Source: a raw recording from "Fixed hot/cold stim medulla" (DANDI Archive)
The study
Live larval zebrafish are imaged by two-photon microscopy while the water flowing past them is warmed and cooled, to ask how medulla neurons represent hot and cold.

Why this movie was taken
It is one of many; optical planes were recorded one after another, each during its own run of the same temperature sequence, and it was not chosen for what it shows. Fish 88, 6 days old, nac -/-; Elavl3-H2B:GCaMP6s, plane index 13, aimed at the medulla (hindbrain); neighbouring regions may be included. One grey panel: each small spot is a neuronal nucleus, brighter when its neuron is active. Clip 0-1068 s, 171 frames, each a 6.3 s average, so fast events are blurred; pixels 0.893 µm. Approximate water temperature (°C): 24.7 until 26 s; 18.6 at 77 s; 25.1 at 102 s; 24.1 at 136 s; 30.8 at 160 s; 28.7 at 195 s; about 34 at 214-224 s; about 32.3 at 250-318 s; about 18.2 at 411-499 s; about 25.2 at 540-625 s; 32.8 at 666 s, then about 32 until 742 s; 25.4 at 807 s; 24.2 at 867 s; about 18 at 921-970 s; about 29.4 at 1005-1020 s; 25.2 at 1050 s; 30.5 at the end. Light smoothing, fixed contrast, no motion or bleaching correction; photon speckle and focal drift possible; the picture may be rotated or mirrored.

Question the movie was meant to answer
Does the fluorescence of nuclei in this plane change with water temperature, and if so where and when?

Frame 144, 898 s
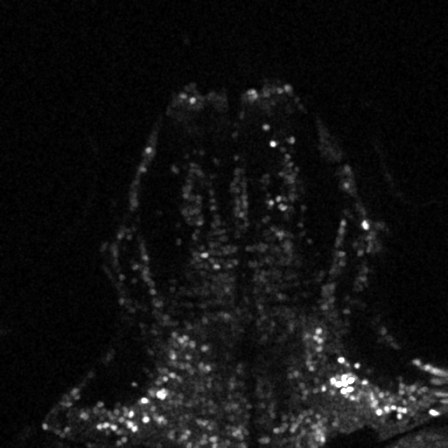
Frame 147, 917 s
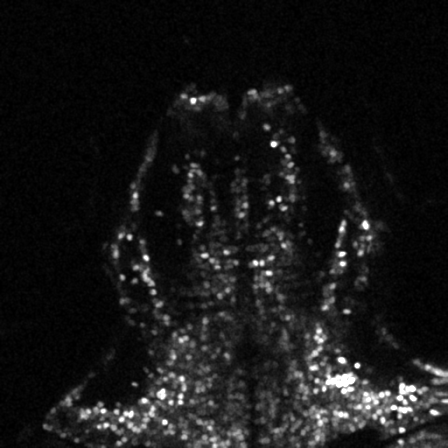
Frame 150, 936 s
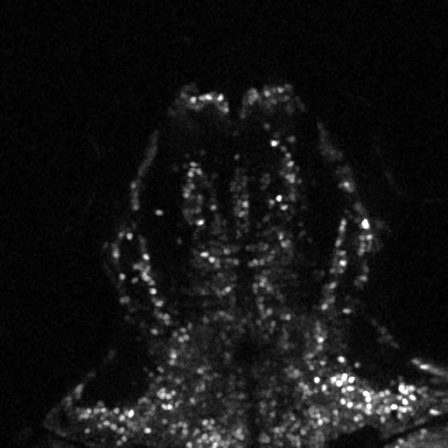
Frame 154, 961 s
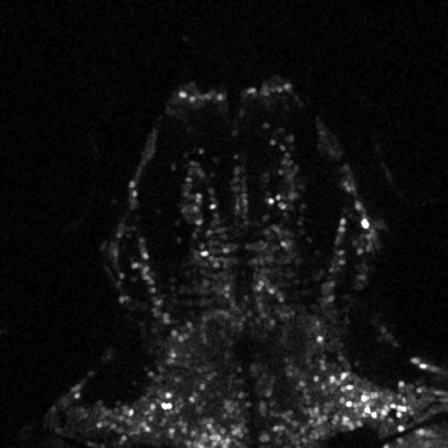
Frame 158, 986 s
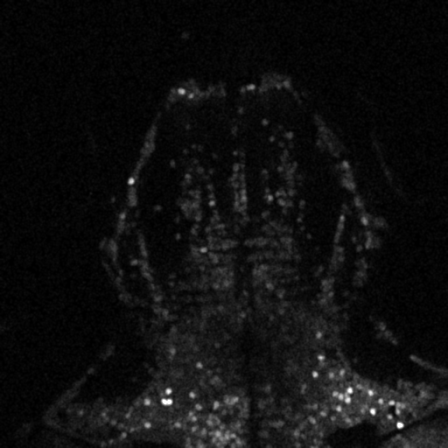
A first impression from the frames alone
A lateral-strip neuron behaves like a sustained cold-threshold detector. Seen in frames: the nucleus is very bright by 898 s, before most of the strip, stays near the top of the range through 974 s, and has faded by 986 s as the water rewarms to about 22 °C. A nucleus in the same position is bright from 446 s to 490 s in the earlier hold, is much dimmer at 515 s, and was bright at 88 s in the first cooling before being dim at 101 s. It is dim at 854 s near 25 °C. Inference: it seems to switch on and off near the same cold temperature and adapts little, so it may report absolute cold. The notes treated it as possibly tonic or rich in sensor, but its dimming near 25 °C argues against both.

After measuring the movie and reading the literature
A fish neuron lit throughout cold water
One brain-cell nucleus in a young zebrafish lit up in all three coolings below about 21 °C and stayed lit in the cold while most neighbours faded, but it did not switch on and off at one fixed temperature, and other long-lasting cold cells occur in all six recordings checked.

Two tests this claim needs cannot be run here: unclipped raw data with depth correction, and holds or ramps of several lengths. What follows rests on one nucleus, three coolings and one fish.

Most cold-responsive nuclei in this plane flare as water cools, then fade while it stays cold. One nucleus on the outer lateral strip lights in 3 of 3 coolings, stays near the display ceiling through the roughly 50 s hold near 18 °C in the third, and is dark at 25 °C and above. Its late-to-early ratio there is 1.00, above all 12 other cold nuclei in its strip (median 0.32, maximum 0.51). It is not extreme in the whole plane: 16 of 171 cold nuclei have a higher ratio. Clipping inflates the ratio, and late in the longer second hold the nucleus flickers and is dimmer, so 'adapts little' holds for the shorter hold only.

Could the recording have produced it? Single-plane imaging with 6.3 s averages, a fixed display ceiling and tissue drift of 11 px could distort it. Averaging blurs switch times by a few seconds; clipping hides decay. But the third fade begins while the plane is unchanged, and the nucleus is dim at 25 °C in a similar plane. The second onset is contaminated by a different plane and merging spots.

The interpretation is half right. The nucleus follows cold level, not cooling rate: a rate-only model reaches R2 0.588, simple level or step models about 0.91. A single switching temperature is disfavoured. On and off in the first and third coolings remain at least 2.4 °C apart whatever lag of 0-10 s is assumed, and 2 s timing errors rarely close the gap (at most 1.3% of draws). Models with a history-dependent threshold or warming suppression predict left-out episodes better, with more parameters. Against this reading, on and off in the third cooling nearly coincide at zero lag. Cause is untested: adaptation, suppression by warming and heat lag at the fish are not separated.

Sustained cold nuclei occur in 6 of 6 movies from three fish, at 12-31% of cold nuclei. Whether they share the history dependence is unsettled: off colder than on in 29/52 at zero lag and 46/52 at 8 s.

The record reports no results and no paper was found. Steady plus direction-dependent cold coding is known in fly afferents (PMC9358291) and absolute-cold cells in fly projection neurons (PMC10624821); mouse lamina I cooling cells adapt in seconds (PMC8374708). What remains new is a zebrafish instance, an ordinary case of a known kind.

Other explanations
1. Fixed absolute-cold threshold near 21 °C (first reader), about 20%. For: step and level models already reach R2 about 0.91; zero-lag on-temperatures agree in coolings 1 and 3 (20.4, 21.0 °C), and cooling 3 has matching on and off at zero lag. Against: off in cooling 1 at 23.7 °C, no common lag, worse left-out prediction.
2. Pure cooling-rate response, under 5%. Against: bright through about 50 s near 18 °C; best rate-only R2 0.588.
3. Focus drift as main cause, under 5%. For: 11 px drift locked to temperature. Against: matched-plane comparisons. It does contaminate hold-2 onset.
4. Non-specific effect of cold on calcium or GCaMP, about 10%. For: cooling raises calcium in larval pretectum and hindbrain (PMC8996001, a check, about 11 °C). Against: most cold nuclei fade during the same hold. No indicator control exists here.
5. Two blended nuclei, under 5%: possible in frames 61-71; in hold 3 position and fitted shape stay steady.

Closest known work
Nearest: PMC9358291 (opened, passages), Drosophila larval CIII cold neurons. Same: steady firing encodes cold magnitude, with adaptation and augmentation or suppression by direction of change. Differs: fly primary afferents, electrophysiology.
PMC10624821 (opened, passages): cites non-adapting fly TPN-II neurons whose firing scales with absolute temperature in the cold range. Differs: fly; its own subject is ON cells.
PMC8374708 (opened, passages): mouse lamina I cooling cells, thresholds mostly 22-27 °C, encode end temperature. Differs: they adapt within seconds and drop on rewarming, more like the majority here.
PMC8996001 (opened, passages): nuclear GCaMP6s zebrafish, gradual cooling to about 11 °C raises calcium. Differs: anaesthesia study, no thermal tuning of single cells.
Left as new: only a zebrafish instance, at single-nucleus level. Search covered openly licensed papers only; Haesemeyer et al. 2018 and Alpert et al. are recalled leads, not opened.

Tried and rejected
Single lag of 0-12 s to merge on and off temperatures: failed. Pure rate model: rejected. Raw brightness as measure of adaptation: clipped, so a fit to unsaturated pixels was added. Frames 58-72 dropped from model fits for plane mismatch. Following the nucleus in planes 11 and 12: compared side by side; plane 11 has a sustained nucleus near x 372, y 217 but identity is unproven. Earlier use of a 5 s lag for the group: swept, and found to set the answer. Not runnable here: unclipped raw data, depth correction, atlas registration, long holds or slow ramps.

